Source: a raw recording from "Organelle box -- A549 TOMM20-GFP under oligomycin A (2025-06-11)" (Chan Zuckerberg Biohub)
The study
Live, uninfected A549 human lung adenocarcinoma cells, GFP-tagged at the endogenous TOMM20 gene, were given oligomycin A (0.5 or 5 µM), which blocks mitochondrial ATP synthase, or the vehicle DMSO, and imaged in 3D starting about 3 h or about 21 h later. Each condition has one well with nine fields; fields of one well may overlap and are not independent replicates.

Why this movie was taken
It is one field of well 01, the vehicle control given DMSO 21 h before the first frame. Top left: TOMM20-GFP (mitochondrial outer membrane). Top right: brightfield, one plane. Bottom left: nuclear stain. Bottom right: merge, GFP green and nuclear stain magenta. Spinning-disk confocal, 0.349 µm per pixel. Only three frames, at 21, 22 and 23 h after treatment, so cells can move, divide or detach unseen between them. GFP is a maximum projection that may not span the whole cell depth. Fluorescence is shown at fixed contrast with gamma 0.7, and the brightest parts can saturate. Bleaching, drift and focus are uncorrected. The field was not chosen for what it shows and may be uneventful.

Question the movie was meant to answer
Without oligomycin, how are mitochondria arranged in these cells, and do they, the nuclei or the cells change over these two hours?

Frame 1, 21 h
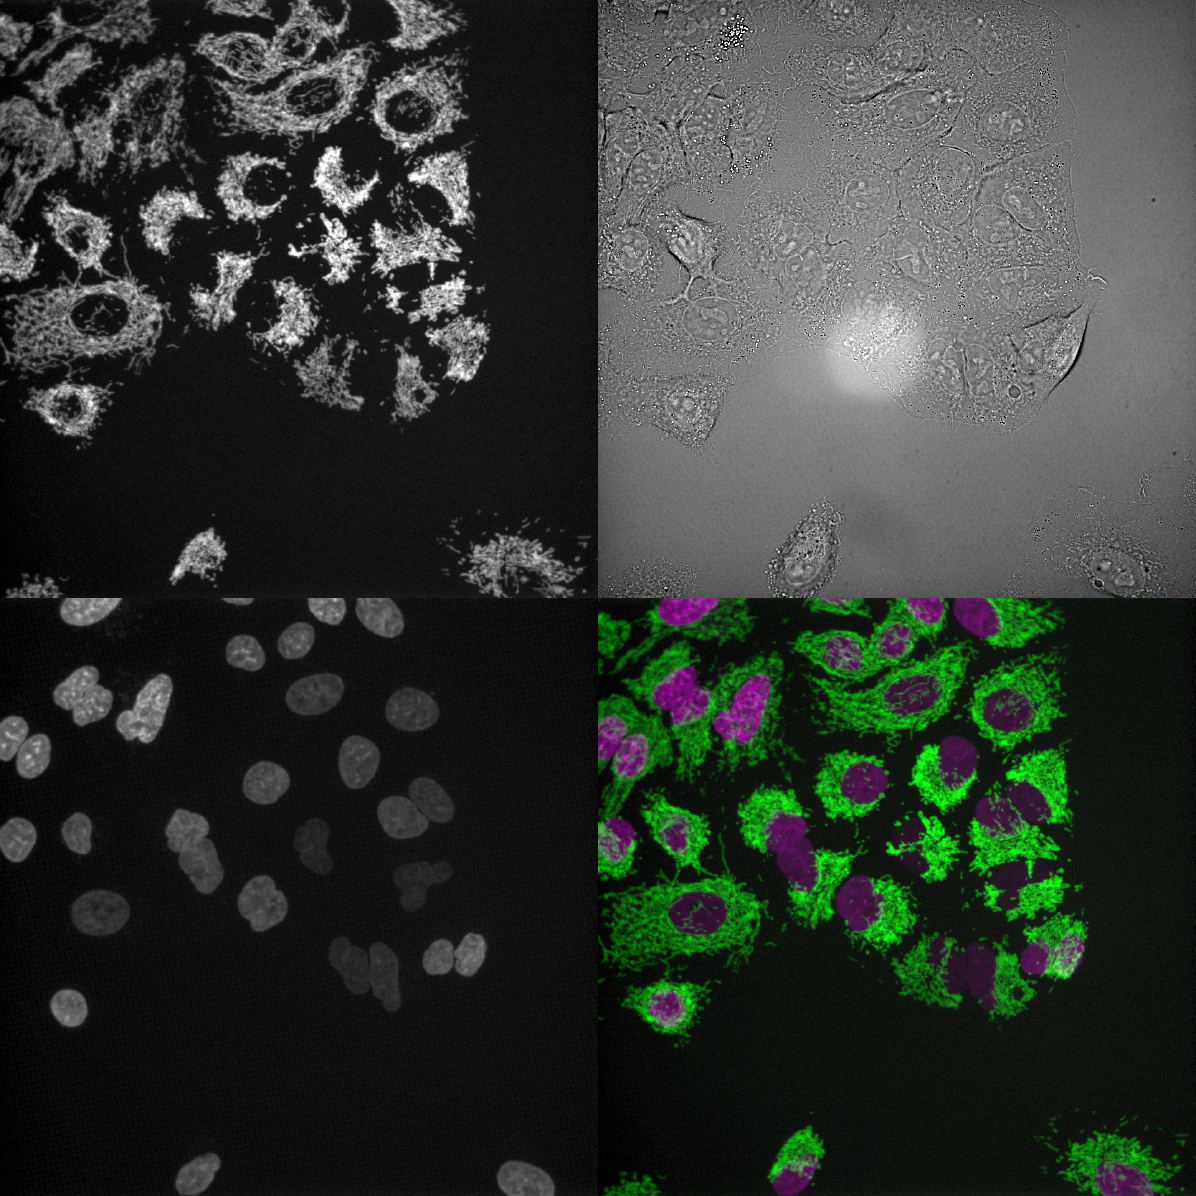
These A549 cells carry GFP on endogenous TOMM20, a receptor in the outer-membrane complex that imports proteins into mitochondria, so the signal maps mitochondrial shape and position, not ATP output or membrane potential. Mitochondria normally divide, fuse and travel along microtubules, while ATP synthase uses the proton gradient to make ATP. Oligomycin blocks that enzyme elsewhere in the experiment; these cells received only DMSO, so they provide the baseline.

At 21 h the cells form a spread epithelial island with a free edge, plus a few separate cells. Their mitochondria are abundant but arranged differently from cell to cell. One large cell holds a net of long tubules encircling its nucleus, with a few crossing it in projection, whereas many neighbours pack theirs into dense crescents on one side of the nucleus, with short pieces scattered outside. Fragments and compact masses therefore occur without the drug. A narrow cell sends branched processes over the large cell, and thin mitochondria appear to run along them.

Most nuclei are smooth ovals, but several are lobed or closely paired, and some within the island stain weakly; their outlines are as crisp as their neighbours', so uneven dye uptake or retention is likelier than focal depth. No mitotic figure is evident.

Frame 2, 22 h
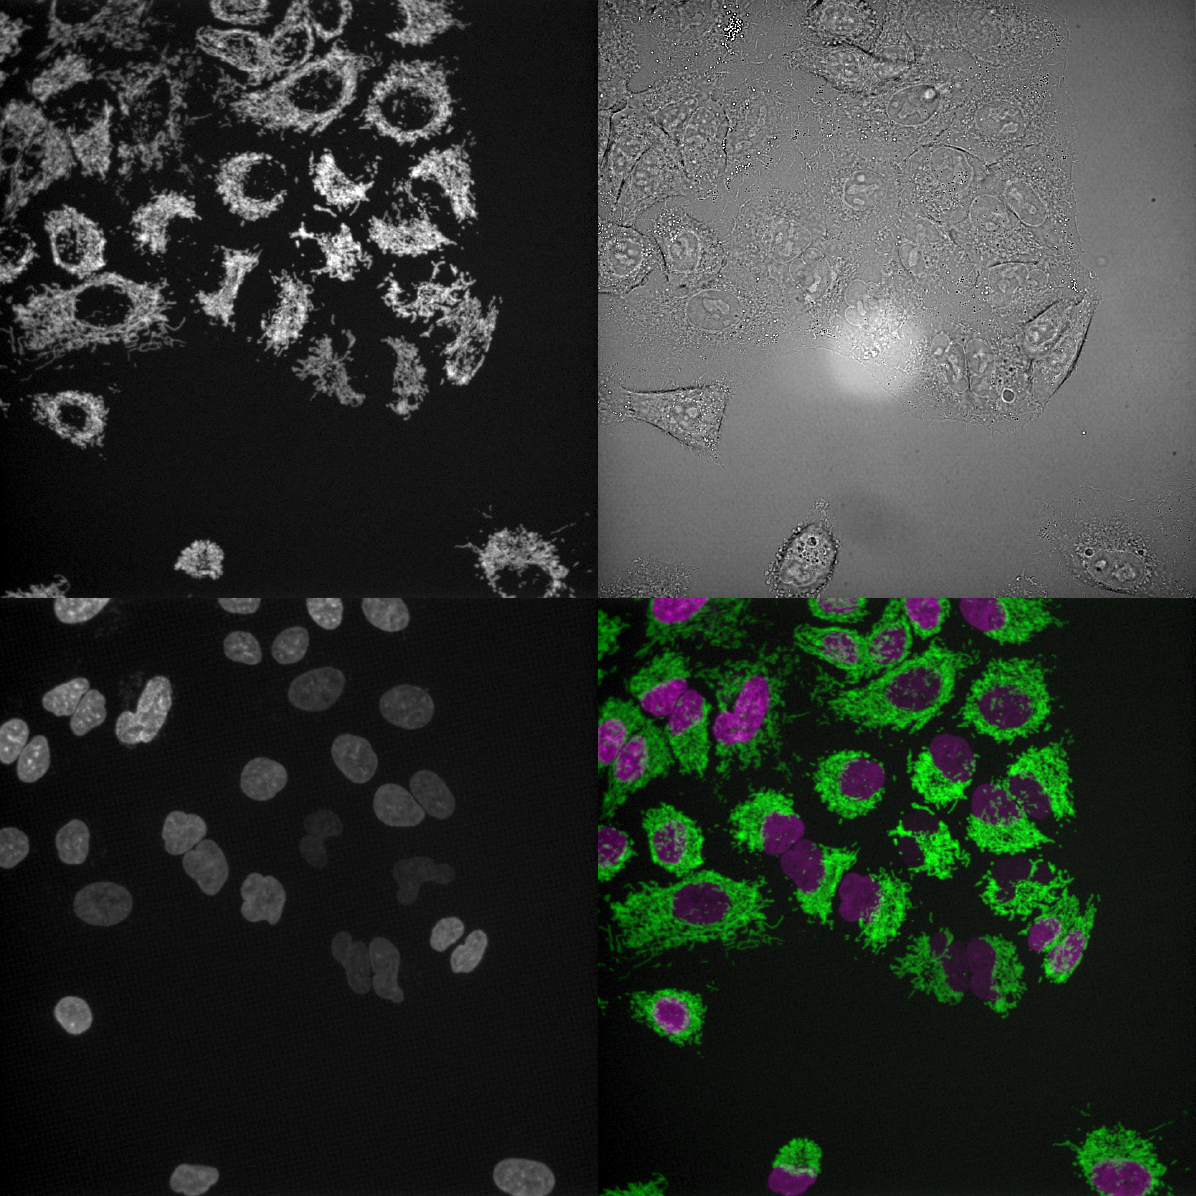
The control cells keep remodelling their shape and their mitochondria together, with no sign of wholesale fragmentation. The narrow cell has withdrawn its branched processes and become broader and rounder, and the mitochondria that already encircled its nucleus now form a wider basket. The large cell beneath keeps long tubules, but its net has been redrawn, with loose strands trailing toward the free edge. In two cells higher in the island the tubules over the nucleus look shorter than an hour before. Changing cell shape probably reorganises the microtubules that carry mitochondria, though an hourly interval cannot separate transport from fusion and fission.

Most crescents within the island stay on the same side of their nuclei, so this asymmetry is persistent. In the separate lower cell, mitochondria draw into a compact cap as the nucleus changes outline and vacuole-like bodies, small an hour ago, become conspicuous; stress or macropinocytosis could explain these, and focus may contribute. The lower-right cell also begins to gather its radiating mitochondria around the nucleus, leaving a few long strands at its edge.

Nuclei typically shift only about 2 µm, and a touching pair in the upper part of the island separates slightly. No mitosis or obvious cell loss is visible.

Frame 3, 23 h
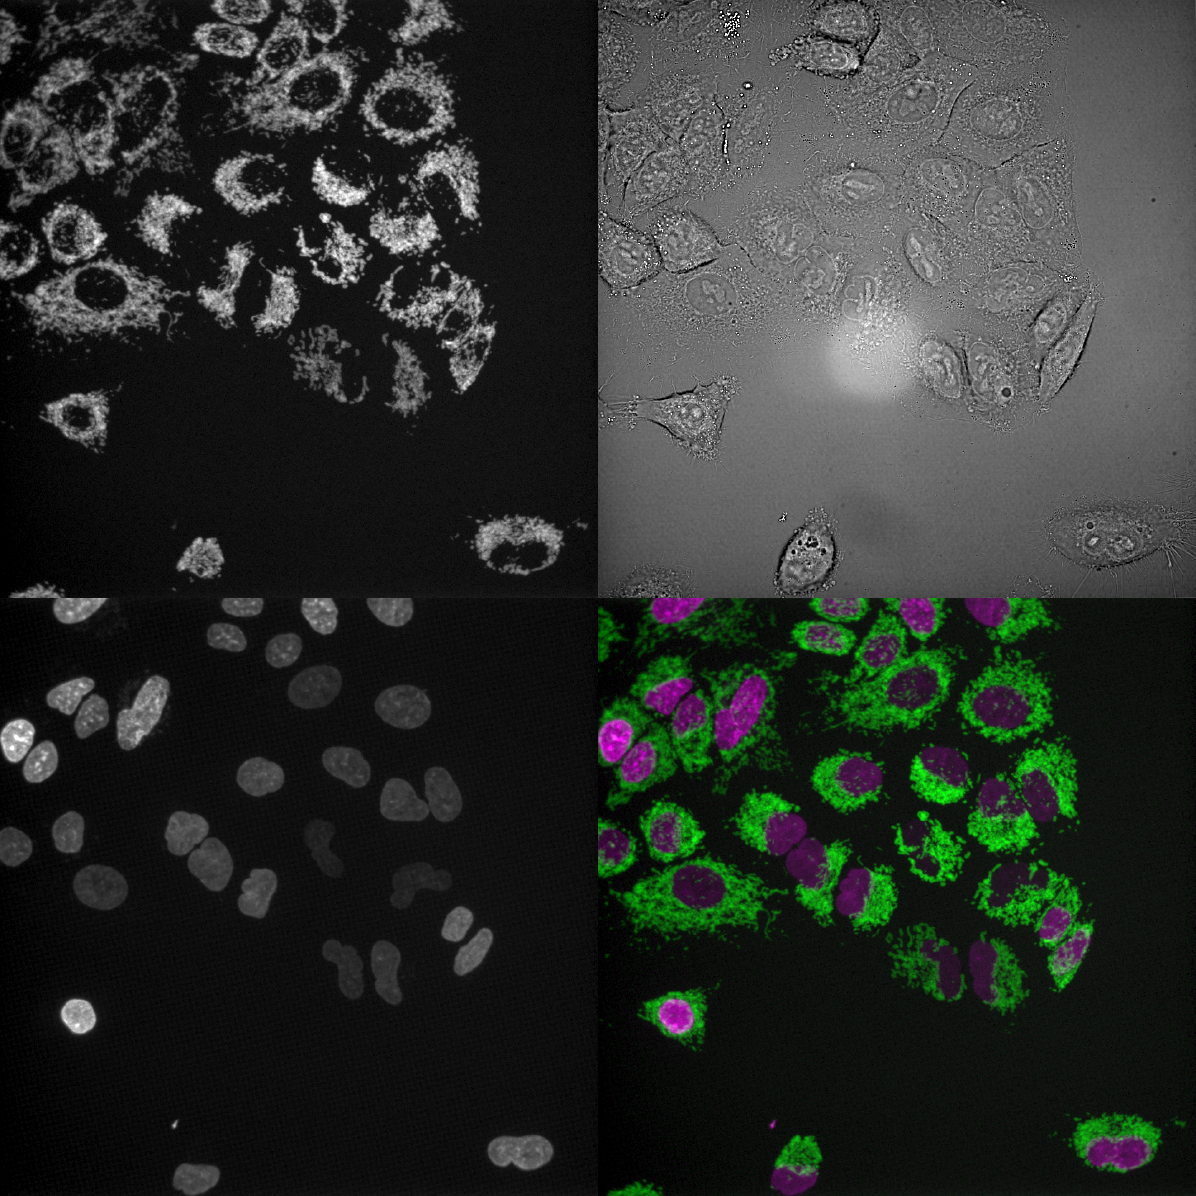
Several untreated cells contract during this hour, and many mitochondrial networks now look shorter and more granular. The large cell has fewer long strands trailing toward the free edge, and one dimmer cell at the margin holds separated, curved rods as it draws in and its nucleus parts from its neighbour's, their centres moving from about 10 to 14 µm apart. Near the top of the island, a stretched cell has rounded up and its mitochondria form a compact oval. Fission outpacing fusion is possible, perhaps from imaging stress, as is crowding of the same mitochondria into less space; sharpness barely falls, so focus is a weak explanation. Because this happens without oligomycin, fragmentation alone would not identify drug action.

The separate lower-right cell has pulled in its body, leaving fine, probably retraction fibres. Its mitochondria, already gathering, now close into a ring, and its nucleus has become bilobed, perhaps deformed by cell contraction; its vacuole-like bodies remain. The isolated cell below the island, already triangular, narrows further and leaves fibres at its tail. Its nucleus takes on nearly twice the stain without changing area much, as does one far-left nucleus, so greater dye uptake is likelier than chromatin compaction alone.

Most island crescents keep their side. No mitosis or clear cell death is visible.

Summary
TOMM20-GFP marks the mitochondrial outer membrane, showing network shape but not ATP output. Mitochondria are normally kept in shape by fusion, fission and transport along microtubules. At 21 h these DMSO-treated A549 cells ranged from a large cell with long tubules encircling its nucleus to island cells with dense crescents beside theirs. By 22 h the narrow cell had withdrawn its processes and its perinuclear ring of mitochondria had widened; the separate lower cell had gathered its own into a cap beside enlarging vacuole-like bodies, and the lower-right cell had begun drawing in its radiating mitochondria. By 23 h the lower-right cell body had contracted, leaving probable retraction fibres and a bilobed nucleus, while its vacuole-like bodies persisted. A stretched upper cell rounded up, and the triangular cell below the island narrowed. Many networks also looked more granular, through fission, crowding or both. Most crescents kept their side, though two weakly stained cells rearranged their mitochondria into partial rings. The coupling of mitochondrial layout to cell shape probably runs through the cytoskeleton, which was not imaged.

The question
Partly answered. Without oligomycin, mitochondria form perinuclear rings, one-sided crescents and tubular nets, with short pieces present from the start (21 h). Cell shape and mitochondrial layout clearly change: the narrow cell between 21 and 22 h, and the lower-right cell over both hours, its body contracting most between 22 and 23 h. The area occupied by mitochondria falls about 14% over two hours, and by 13–17% in three other control fields of this well, so this drift is shared by untreated cells; bleaching may contribute. The granular look is judged by eye; measured tubule segments did not shorten clearly. Most nuclei move only about 2 µm per hour with modest shape changes, apart from the bilobed and brightened ones at 23 h. No mitosis or clear death is visible here, but a metaphase cell in another field shows that cells in this well still enter mitosis. One field cannot define the normal range or show an oligomycin effect.

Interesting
1. Some neighbouring cells form mirror-image pairs in all three frames: their nuclei lie close together and their mitochondria face outward. They could be sister cells, or contact could be orienting their microtubules. The arrangement is clear, its cause unknown. Lineage tracking plus centrosome and microtubule labels would test this.

2. The four weakest nuclei, inside and at the lower margin of the island, are all lobed and remain so for two hours, although their cells have well-resolved mitochondria. But one of the brightest nuclei is lobed too, and another control field has weak nuclei that are smooth ovals, so the link between shape and weak staining is doubtful. The weak cells may share ancestry, DNA content or dye efflux: about 1% of A549 cells excluded Hoechst in one study, and such cells had more ABCG2 mRNA (PMC5354815). The cause is speculative. An ABCG2 inhibitor, DNA measurement after fixation and a lamin stain would separate these.

3. Two nuclei brightened about 1.8-fold between 22 and 23 h: that of the triangular cell and one at the far left without obvious contraction. The first kept nearly the same area while its total stain almost doubled, and in three other control fields about a fifth to a third of tracked nuclei brightened at least 1.4-fold in the same hour. Patchy dye entry or retention therefore explains this better than contraction, with moderate confidence; reduced membrane integrity is possible. The bilobed nucleus of the contracting lower-right cell is a separate change. A membrane-impermeant dye and frequent 3D imaging of total nuclear stain, with myosin inhibition, would test both.

